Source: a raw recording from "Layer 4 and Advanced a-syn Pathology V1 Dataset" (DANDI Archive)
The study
Alpha-synuclein preformed fibrils, which seed Lewy-like aggregates, were injected into mouse primary visual cortex (V1). Neuronal calcium was then imaged there in living mice, in layer 4 (Scnn1a-Cre:GCaMP8s, 3-6 months after injection) and at an advanced stage (Thy1-jRGECO1a, 11-13 months).

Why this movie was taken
It is one of many runs collected to follow neuronal activity as pathology advances. This is a spontaneous activity run in Thy1-jRGECO1a mouse 1222, 12 months after injection; the file does not say whether the mouse got fibrils or was a control. Two-photon imaging of jRGECO1a, a red calcium indicator in excitatory neurons that brightens when they fire; it does not label aggregates. Left: fluorescence, fixed contrast. Right: same field, dF/F against each pixel's 30th percentile in this clip, black 0% to white +34%; fine speckle is noise and embossed edges are tissue motion. The clip is an excerpt (raw frames 1380-1979 of 3000, 10 per second), 0 to 59.6 s in 150 frames, 4 raw frames averaged in each, rigidly aligned and smoothed in space and time, so brief events are blurred. Bleaching is not corrected. Spatial scale is not recorded; the picture may be rotated or mirrored.

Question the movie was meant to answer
Without a stated visual stimulus, which parts of this field change in calcium signal, when, and are the changes isolated or shared?

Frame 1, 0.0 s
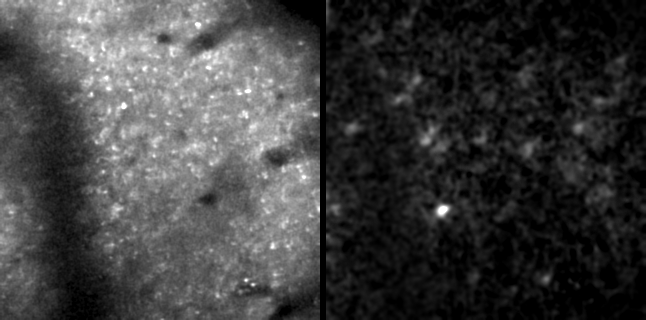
Excitatory neurons of mouse primary visual cortex are being filmed at work, with no stated visual stimulus. When such a neuron fires, voltage-gated channels admit calcium, which binds jRGECO1a and brightens it; calcium is then pumped out and the signal fades. In Thy1-jRGECO1a V1 the half-decay after a response is only about 0.1-0.2 s [PMC6181368], so an elevation lasting well over a second here probably needs continued firing, whereas the averaging in this clip spreads a single brief event over about a second. The labelled tissue is a dense mesh of neuropil, probably dendrites and axons, with ring-like profiles that fit somata with unlabelled nuclei, since this indicator carries a nuclear export signal. Some bright puncta may be lysosomal deposits, where the indicator accumulates in these mice [PMC6181368]. A broad dark band and smaller dark gaps are probably blood vessels or their shadows; the band still carries about 40% of the neighbouring fluorescence, so it is not free of neuropil signal.

In other work, cortical alpha-synuclein pathology seeded by fibrils raised spontaneous activity and synchrony [PMC8643497]. Aggregates are unlabelled here and the treatment is unknown, so this run can show only the activity pattern, isolated or shared.

At this moment the network is mostly quiet. One compact site beside the dark band reaches the top of the dF/F scale, probably a single soma or thick process after a burst. Several fainter patches suggest weak or decaying activity, but one frame cannot establish whether they are coordinated.

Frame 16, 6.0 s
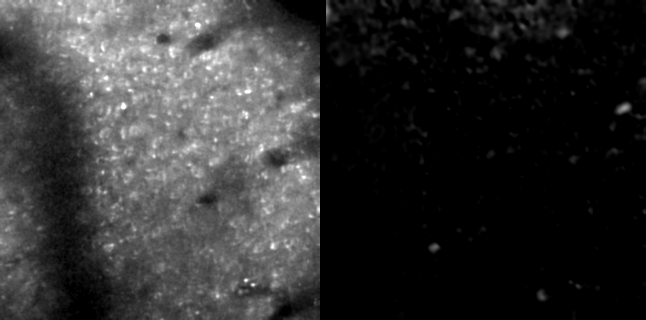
Excitatory neurons here are active in turn rather than together. The site beside the dark band stays at the top of the scale to 0.8 s and is gone by 2.0 s, as expected when spiking stops and calcium is cleared. Others take over: a compact site between the band and the elongated gap saturates from 1.2 to 2.0 s, one far across the field peaks at 2.0 s and is fading at 3.2 s, and another near the central dark gap is high at 3.2 and 3.6 s. An elongated patch persists from 4.0 to 4.8 s, probably a dendrite or axon lying in the plane, and a site beside the elongated gap saturates at 4.8 to 5.2 s. Neighbouring sites sometimes rise within the same second, but this is too little to show coupling. Fine detail blurs by about 7% near 2.0 s, so a small focal shift makes the fainter rises then less certain.

By 6.0 s nearly the whole field has fallen below its baseline. The drop is about 8% from the 3.6 s peak, and fixed puncta and cell outlines keep their contrast, which defocus or general dimming would reduce. A shared fall in neuropil calcium is therefore the likelier cause, and the dark band falls too because it carries scattered or out-of-focus neuropil light. This is a modest quieting, not network silence.

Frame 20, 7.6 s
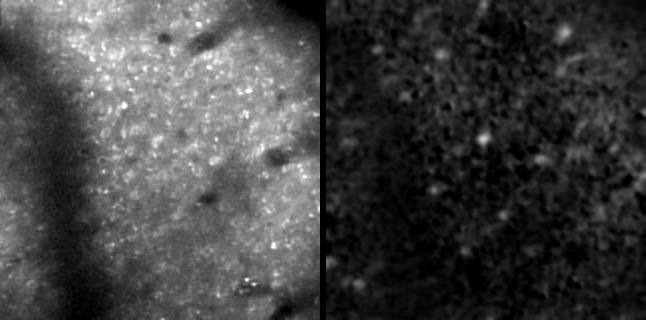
Excitatory neurons now show a partly shared rise in calcium, but through a different set of sites. The compact site that was brightest at 6.0 s, on the side far from the dark band, has nearly faded by 6.4 s, and two others dim with it. From 6.8 s new sites climb at widely separated places. The one near mid-field appears clearly at 7.2 s and is the strongest at 7.6 s, while a thin curved process ending in a rounded spot brightens over the same interval, probably a dendrite or axon filling with calcium. The site beside the elongated gap that saturated at 4.8 to 5.2 s also rises again, more weakly, probably renewed firing of the same cell.

The surrounding neuropil recovers by about 6%, as many axons and dendrites firing together would produce. The dark band recovers by a similar fraction, which neuropil light scattered into it would explain, and fine detail does not sharpen, so refocusing is unlikely. Striped patches do mark a sideways shift of less than a pixel around 7 s. In other work, arousal depolarises V1 and then hyperpolarises it [PMC5883328]; whether arousal changed here is not recorded.

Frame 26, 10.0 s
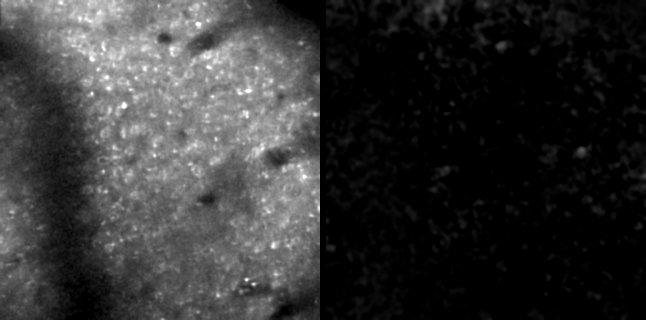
Excitatory neurons pass activity on to new sites while the neuropil signal swings up and down around them. The mid-field site has dimmed by 8.0 s, and most of its companions fade by 8.4 s. They stay dim when the background recovers at 8.8 s, so their calcium probably really was cleared. A site near the dark band takes over at 8.0 to 8.4 s, then a neighbour at 8.8 to 9.2 s. At 9.2 s several patches beside the dark gap far from the band are raised together, perhaps shared local input, though the streaky texture there shows that motion at a vessel edge could mimic this. One compact site there outlasts them, peaking at 9.6 s.

By 10.0 s nearly everything has dropped below baseline, yet that site persists and another appears near the elongated gap. The field falls by about 7% between 9.2 and 10.0 s while fixed fine detail keeps its contrast and place. A shared fall in neuropil calcium fits this better than brain movement, as it did at 6.0 s. The dark band follows because neuropil light reaches it, so its dip is no evidence of motion.

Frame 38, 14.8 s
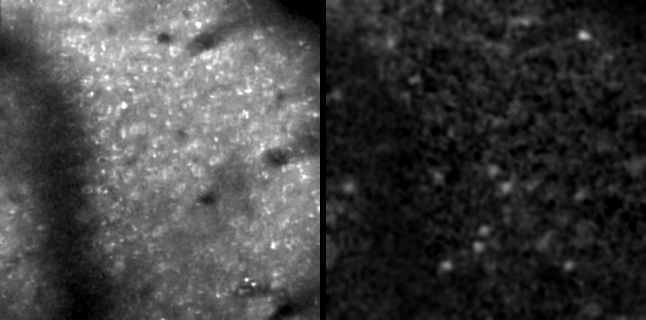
Excitatory neurons move from one dominant, isolated event to weaker activity shared by many sites. The field-wide dip deepens at 10.8 s. By 11.6 s, while much of the field is still low, one compact site between the dark band and the elongated gap has reached the top of the scale. It is the same site that saturated at 1.2 to 2.0 s, so probably one neuron firing again after about ten seconds. It stays high through 13.2 s and is gone by 14.0 s. So fast a rise, held for over a second by a fast indicator, suggests a burst or train that keeps calcium entering faster than it is cleared. The site is evident in fluorescence too and ignores its surroundings, so motion is unlikely.

A site beside the central dark gap is raised at 12.4 and 13.2 s, nearly lost at 14.0 s and back at 14.8 s, probably firing again. Patches at the elongated gap at 13.2 s may be active cells or vessel-edge motion.

By 14.8 s at least seven scattered sites are up together, mostly weakly, with a faint thin process leading toward one. The neuropil rises by only about 2%, and the dark band by as much in proportion although the display shows it less. Common drive is plausible here, though unproven.

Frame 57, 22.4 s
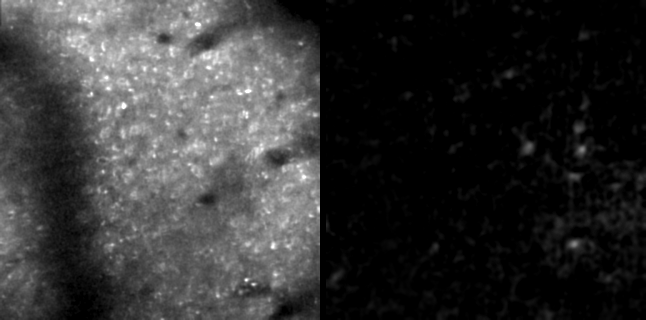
Excitatory neurons lose the shared rise seen at 14.8 s and return to scattered, rotating activity, but one site keeps coming back. Most of the 14.8 s group has faded by 16.0 s, and a different set is up at 17.2 s. At 18.4 s a site across the dark band, at the edge of the field, is near the top of the scale and is gone by 20.0 s, probably a brief burst, though frame-edge motion could add to it. Two widely separated sites then peak together at 18.8 to 19.2 s, one beside the elongated gap and one beyond mid-field.

The recurring site, in mid-field, is weak at 14.8 s, raised at 17.2 s, barely visible at 18.4 s and moderate from 19.2 s. It saturates from 20.4 to 21.2 s, peaking at 20.8 s at about 45% above its surroundings, and is gone by 22.4 s. This suggests repeated firing with calcium clearance between episodes. Two sites nearer the band are bright with it at 20.4 s, so this event is partly shared.

The dips at 20.0 and 22.4 s are shallow, about 2% below the mean, and fixed fine detail loses little or no contrast. They fit modest neuropil quieting better than movement. Patches by the dark gap at 22.4 s may be motion.

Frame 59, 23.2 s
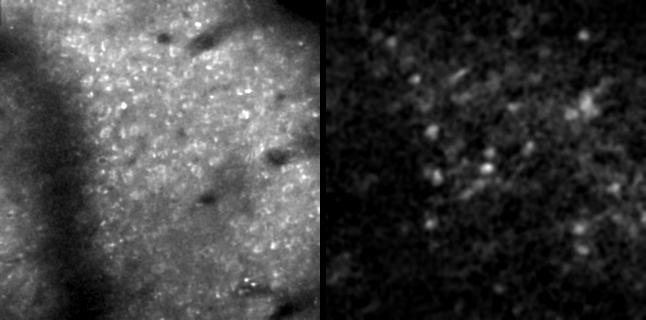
Excitatory neurons swing from a dip with few raised sites to a widely shared rise, with about ten scattered sites up together by 23.2 s. A compact mid-field site is detectable at 22.8 s, when the background is still mostly low, and becomes the strongest by 23.2 s. It lies about one cell diameter from the recurring site of 20.8 s, so it is probably that neuron's neighbour. A fainter neighbour joins it, and an oblique streak nearby is probably a dendrite or axon. Sites along the edge of the dark band, and a cluster beyond the dark gap, climb over the same interval.

A few sites go the other way: two beside the dark gap fade while their surroundings brighten, so a uniform brightness recovery cannot explain everything. Calcium clearance or a vessel-edge shift could.

The neuropil rises by about 4% from its low point at 22.4 s, while fixed fine detail gains only about 1%. A change of focus therefore explains little, and near-synchronous firing under common drive, perhaps an arousal fluctuation, is the likelier reading. Its source is not recorded.

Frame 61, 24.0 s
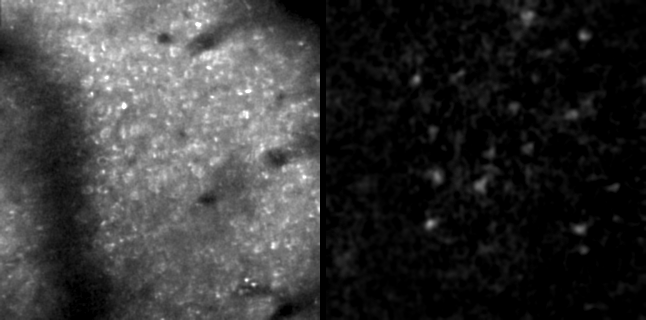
Excitatory neurons do not let go of the shared rise all at once: its members peak and fade on their own schedules, arguing against a single synchronous burst. The dominant mid-field site is already weaker by 23.6 s and almost gone by 24.0 s, probably calcium clearance after brief firing. Just beside it, the end of the oblique streak condenses into a compact site at 23.6 s and becomes the strongest left in mid-field, so a cell body or a process crossing the plane may be there as well as the dendrite or axon I suggested. The neighbour on the other side holds its place, so sideways drift is unlikely to explain the handover.

A site beside the dark band also peaks at 23.6 s. By 24.0 s the neuropil has dropped by about 3% while fixed fine detail keeps its contrast, so it has probably quieted rather than left focus. Still, many sites stay visible, and one near the field edge, faint at 23.6 s, brightens against the fall, suggesting local calcium entry.

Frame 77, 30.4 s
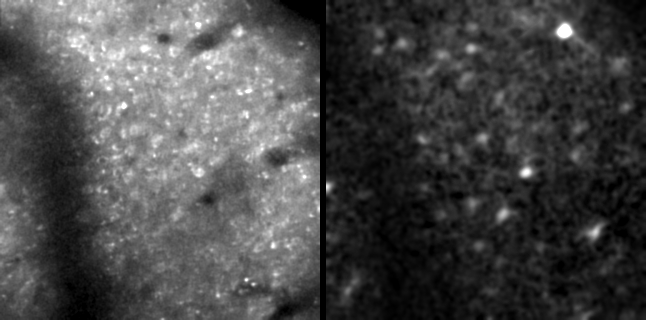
One excitatory neuron now dominates the field. Beside the elongated gap, the compact site that also fired near 5 s reaches the top of the scale by 27.2 s and is still there at 30.4 s, the longest elevation followed so far. Under the clipped display its fluorescence peaks at 28.8 s at about 90% above baseline, sags by 29.6 s and peaks again at 30.4 s near double its baseline, so at least two firing episodes probably keep calcium high. A rounded bright body has also appeared in fluorescence, and a thin process leads from it, most clearly at 30.4 s, so this is probably a soma with a dendrite. Treatment is unknown, so prolonged activity cannot be read as pathology.

Other sites are briefer. The recurring mid-field site saturates again at 25.2 to 26.0 s, alongside one across the dark band; both are gone by 27.2 s, when another site flares once. The field-wide dip at 29.2 s leaves fixed fine detail intact, so it is probably neuropil quieting, and the dominant neuron ignores it.

By 30.4 s the neuropil and many scattered sites rise together. The brightest mid-field one had glowed faintly at 26.0 and 27.2 s while the recurring site faded, so nearby cells need not fire together.

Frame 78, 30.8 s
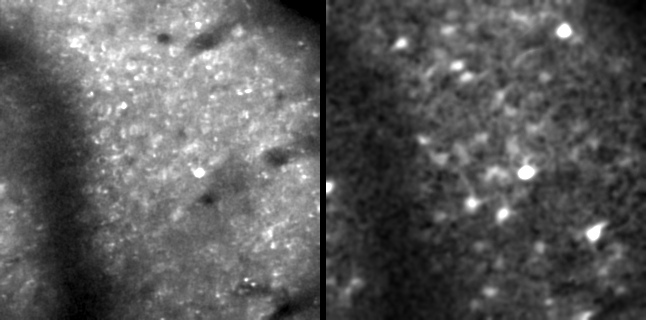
Several excitatory neurons now fire hard within the same 0.4 s, so the long-lasting neuron by the elongated gap is no longer alone at the top of the scale. The brightest mid-field site intensifies in place and becomes one of the brightest bodies in fluorescence, as expected if spiking admits calcium faster than it is cleared. Two sites near the central dark gap climb with it, one from a faint glow, with thin processes leading away. Another beyond the gap saturates with a tapered extension; the same site had peaked at 2.0 s. These shapes suggest somata with proximal dendrites.

Near the dark band, a close pair brightens while a site raised at 30.4 s nearby fades, so recruitment is selective. The neuropil reaches about 10% above its mean, twice any earlier peak, and the dark band rises nearly as much in proportion, as scattered neuropil light would make it do. Fixed fine detail changes by only about 2%, so refocusing adds little. The strong sites keep their positions and gain roughly 20 to 45% over their surroundings. More sites are active together than at any earlier moment and more than independent timing would predict, making this the best evidence so far for shared activity. Common input or arousal could drive it; direct connections cannot be inferred.

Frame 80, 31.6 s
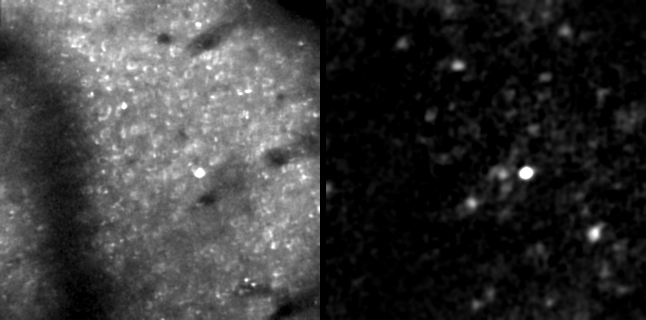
The shared firing of these excitatory neurons breaks up cell by cell. By 31.2 s, while the neuropil keeps most of its rise, one of the two neurons near the central dark gap has lost over a third of its signal as the other still climbs, the long-active neuron by the elongated gap has fallen to less than half its peak, and one of the close pair near the dark band has faded while its partner brightens. Spiking has probably stopped or slowed at different times, leaving pumps to clear the calcium. A common input may therefore have recruited these cells together without setting how long each stayed active.

The mid-field neuron reaches its own peak at 31.6 s, so it is probably still firing, and the one beyond the gap stays strong. Most other sites dim at 31.6 s as the neuropil drops by about 7% within 0.4 s. Fixed fine detail does not weaken with it, so a focal shift is unlikely; the neuropil's axons and dendrites have probably fallen quiet together just after their strongest shared activity. The thin processes fade with them.

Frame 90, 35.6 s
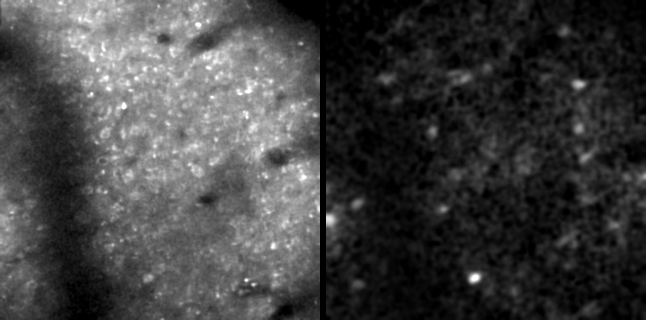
The excitatory neurons recruited around 30.8 s finish clearing their calcium, and a different set then becomes active. The mid-field neuron falls from the top of the scale to a faint remnant by 32.4 s and loses its bright body in fluorescence. It is still weak when its surroundings recover at 33.6 s, so the loss is not just the field-wide dip. It is gone by 34.4 s. The indicator loses its signal within a fraction of a second, so this weak tail suggests a few late spikes. The neuron beyond the dark gap fades on a similar schedule.

The dip at 32.4 s takes the field about 6% below its mean directly after its highest peak, while fixed fine detail keeps its contrast and place. It is the clearest case here for a shared fall in neuropil calcium rather than movement; the smaller dip at 34.4 s looks the same.

By 35.6 s a rounded body near the dark band is strongest, having risen within 0.8 s, probably a soma beginning to fire. A site at the far field edge, across the band, is also up, though edge motion could contribute. Two sites beyond mid-field were already faint at 34.8 s, so recruitment is staggered. About ten sites and the neuropil rise together, so shared input is plausible.

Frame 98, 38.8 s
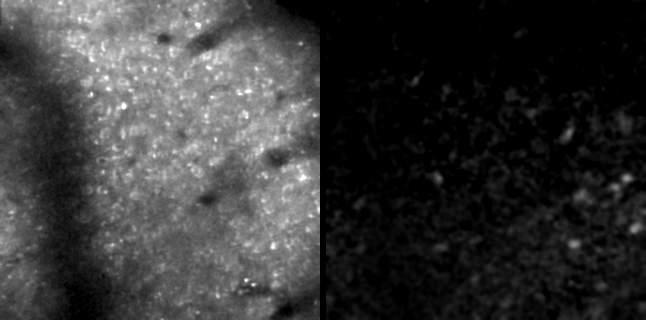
Excitatory neurons complete the wave begun at 35.6 s one by one, and activity then passes across the field. The soma near the dark band is still strong at 36.0 s, when another across the band reaches the top of the scale, and a third, near the elongated gap, peaks at 36.4 s. By 36.8 s the first has gone and the others are fading, as expected once spiking stops and calcium is cleared. With about ten sites active at 36.0 s, this is the broadest shared episode since 30.8 s.

A rounded body between the band and the central dark gap is faint at 36.8 s, saturates by 37.2 s, holds at 37.6 s and is gone by 38.4 s, probably a soma firing a short burst. A diffuse glow beside it could be local neuropil, its dendrites or an out-of-focus cell. At 37.6 s a site beyond the gap takes over, joined by edge sites by 38.4 s; this could be chance succession rather than propagation.

The dip by 38.8 s is confined mainly to the elongated-gap side, where the signal sits about 3% below its mean and fine detail weakens by almost as much. Tilt is therefore a real possibility here, unlike in the field-wide dips, so which neurons appear active may be partly biased by focus.

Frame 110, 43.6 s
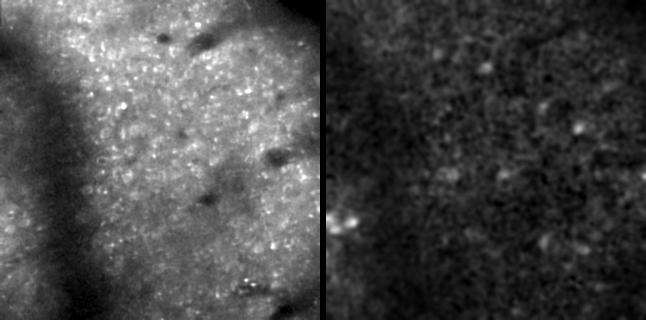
Excitatory neurons pass through about four seconds of sparse, weak activity, then rise together again. A compact site near the dark band is up at 39.6 s and still visible at 40.4 s, although nearly everything around it has dropped, so it probably reflects local firing. Single sites elsewhere follow, one low in the field at 41.2 s and one beyond the dark gap at 42.0 s, with no sign of coordination. The low background at 40.4 s leaves fixed fine detail sharp, so the neuropil has probably quieted; at 42.0 to 42.8 s detail softens by about 1 to 2%, so a small focal change may add to the dip and its one-sided recovery.

By 43.6 s two or three adjacent bodies across the dark band reach the top of the scale, having been indistinct 0.8 s earlier; they also brighten in fluorescence, so probably neighbouring somata are bursting, though frame-edge motion could add. A few distant sites rise too, one patch already faint at 42.8 s. The neuropil climbs by about 8% from 42.4 s and the dark band by a similar fraction. Shared input is plausible, but fine detail sharpens by roughly 5% over the same interval, so refocusing may inflate the change.

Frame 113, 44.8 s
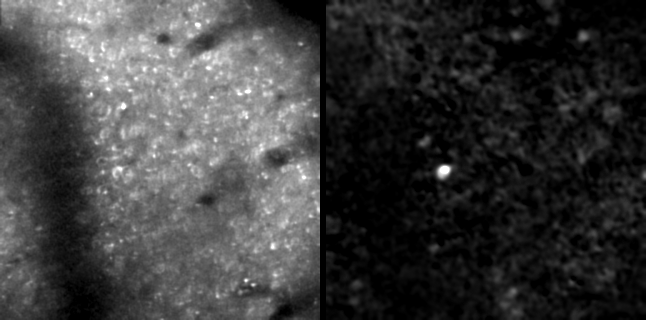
Excitatory neurons turn the shared rise of 43.6 s into one dominant, local event. Beside the dark band, a broad faint glow gives way to a compact site by 44.0 s, which reaches the top of the scale by 44.4 s and stays there at 44.8 s. It appears as a bright spot in fluorescence too, and holds while the surrounding neuropil falls, so calcium entry from a burst is much likelier than refocusing. The spot abuts a ring-like profile, probably another soma with an unlabelled nucleus, so it could be a small cell body or a thick dendrite cut across.

The adjacent bodies across the band stay high at 44.0 s, largely fade by 44.4 s and are gone by 44.8 s. Most of that loss precedes the deepest field-wide drop, which favours calcium clearance after brief, loosely shared firing. A site near the far edge brightens by 44.4 s and persists, so recruitment remains staggered.

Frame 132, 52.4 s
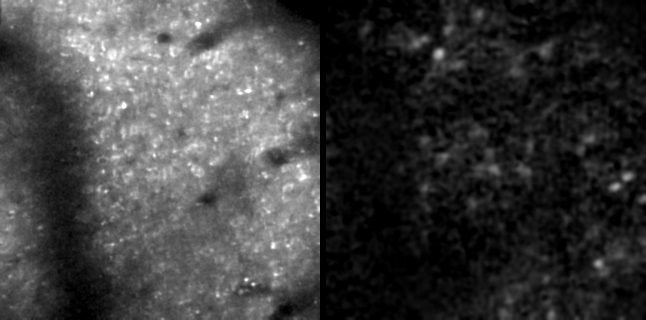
Excitatory neurons fall back to sparse activity, and then the immediate neighbour of the neuron that dominated at 44.8 s has its own event. The earlier site is gone by 46.0 s, as expected after calcium clearance, while the mid-field neuron that was strongest at 31.6 s is weakly raised. The neuron by the elongated gap also rises briefly, near 48.4 s. At 50.8 to 51.2 s activity saturates beside the dark band again, but slightly to one side, on the ring-like profile the first site abutted. That body brightens in fluorescence too while its surroundings stay low, so this is probably a second soma bursting about seven seconds later. It is the same body that saturated at 37.2 s. Adjacent cells can thus be strongly active at separate times.

By 52.4 s it has faded, and a rounded body between the band and the elongated gap is raised, at the site that dominated at 11.6 s. A close pair near the dark gap far from the band and many weaker sites are up too. Neuropil and dark band rise modestly, so weak shared input is plausible.

Dips of 5 to 6% at 47.2 and 50.0 s, with recovery between, leave fixed fine detail almost unchanged. They fit recurring neuropil quieting better than movement.

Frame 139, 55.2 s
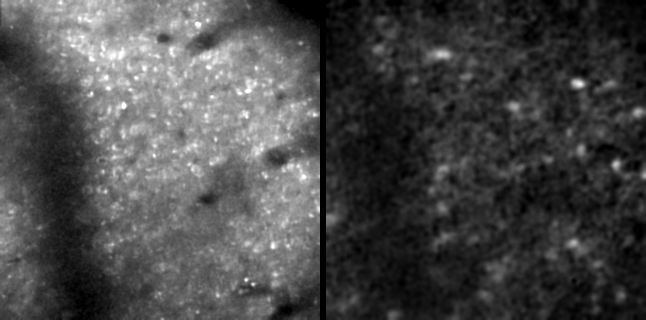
Excitatory neurons pass activity through several separate sites before the shared rise returns. In mid-field, an angular site, faint at 52.4 s, intensifies by 52.8 s and holds at 53.2 s while most of its surroundings fall, probably a bursting soma with the base of a dendrite. It is the recurring neuron that saturated at 20.8 and 25.6 s. A weaker neighbour, on or near a ring-like profile, outlasts it slightly; both have largely faded by 54.4 s, as calcium clearance would produce. At 53.6 to 54.0 s a site nearer the dark band and another low in the field, the latter saturated, are up together, far apart.

Between the band and the elongated gap, the body active at 52.4 s dims, then strengthens again from 53.6 s and spreads into a stretched outline by 54.8 s, probably firing again with an adjacent process, although motion could contribute. Across the field, another site climbs gradually from 53.2 s to near the top of the scale at 55.2 s. Its rise begins during the lull, so firing is likelier than refocusing alone.

By 55.2 s many scattered sites are up and the neuropil has risen about 5% in 0.8 s. The dark band rises equally in proportion, as scattered neuropil light would, while fine detail sharpens by only about 1%. Shared input is the likelier cause, with at most a small part from focus.

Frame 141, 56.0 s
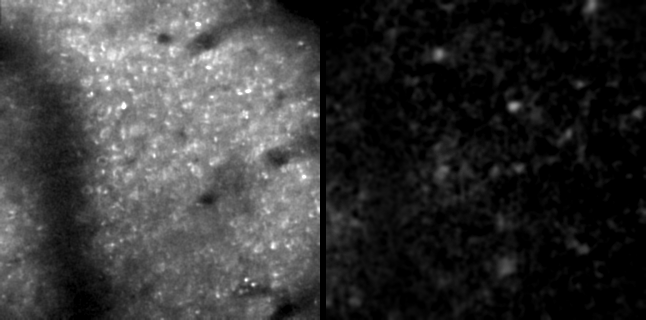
Excitatory neurons hand the lead from one cell to another as the shared rise of 55.2 s breaks up. The mid-field site, only moderate at 55.2 s, comes near the top of the scale at 55.6 s, when the neuropil is slightly lower, and stays the strongest at 56.0 s though dimmer. A rise against a falling background points to calcium entry from a brief burst. The neuron that had climbed gradually across the field is a little weaker at 55.6 s and nearly gone by 56.0 s, as is the site at the vessel-like dark gap; firing probably stopped in the first, while motion could contribute at the gap.

Between the band and the elongated gap, the stretched body shrinks to a rounded spot in place, so a soma with a fading adjacent process is likelier than sideways drift.

By 56.0 s the neuropil has dropped by about 4% in one step. Fixed fine detail weakens by only about 1%, so the neuropil has probably quieted, and less near the band than elsewhere. An edge site brightens against the fall, but frame-edge motion is possible.

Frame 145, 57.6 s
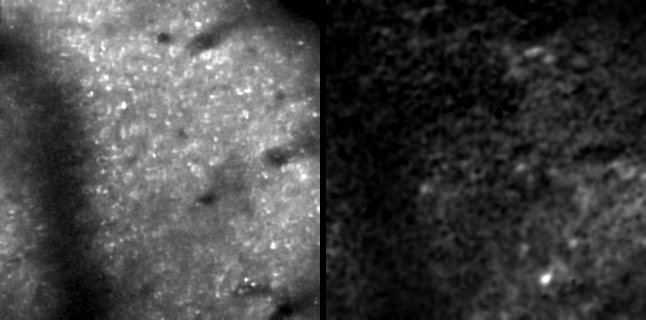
Excitatory neurons keep handing activity on one at a time, with two strong events that barely overlap. The mid-field neuron is gone by 56.4 s, and the rounded soma between the band and the elongated gap fades by 57.2 s, consistent with calcium clearance. Beside the dark band, a compact site appears at 56.4 s, saturates at 56.8 s, holds at 57.2 s and is nearly gone by 57.6 s. Its surroundings stay low, so a brief burst is likelier than refocusing.

Far from it, low in the field, another site is faint at 57.2 s and saturates by 57.6 s. A thin, bent process leads away from it, so this is probably a soma and dendrite filling with calcium. It is the site that saturated at 53.6 s, so the same neuron is bursting again after about four seconds. The timing alone does not show transmission between the two sites.

The neuropil recovers first and most strongly on the side beyond the dark gap, reaching about 7% above its mean in the lower field against 2% on the elongated-gap side. Fine detail there sharpens by only about 2%, so regional neuropil activity probably accounts for most of it. Diagonal streaks show that some tissue motion or tilt adds to the one-sidedness, and patches along the elongated gap may be motion.

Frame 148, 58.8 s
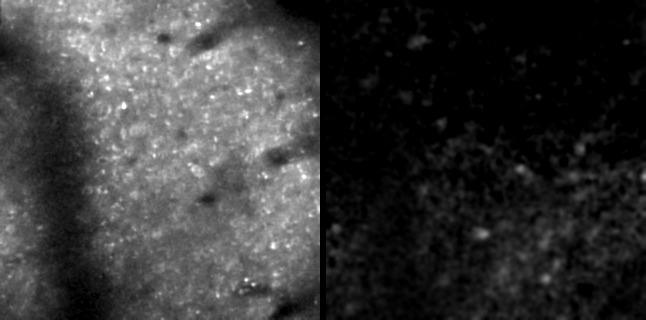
Excitatory neurons end one strong event and pass activity to weaker sites while the neuropil falls on one side of the field. The probable soma low in the field stays at or near the top of the scale to 58.4 s, then drops to a faint remnant by 58.8 s. The neuropil around it changes less, so calcium clearance after a burst is likelier than lost focus.

A site beside the dark band, the one that saturated at 56.8 s, and one near the central dark gap strengthen together to 58.4 s. The first is almost gone by 58.8 s, but the second only dims, with a short extension that may be a dendrite; overlapping firing again ends separately. By 58.8 s a new site between the band and the central gap has appeared within 0.4 s, against a falling background, suggesting local calcium entry.

The elongated-gap side loses about 5% from 57.6 s and displays as nearly black while the opposite side stays above its mean. Fine detail on the darker side weakens by only about 2%, so tilt may contribute but a regional fall in neuropil calcium probably does more. The gap patches vanish with it, consistent with motion or with activity ending there.

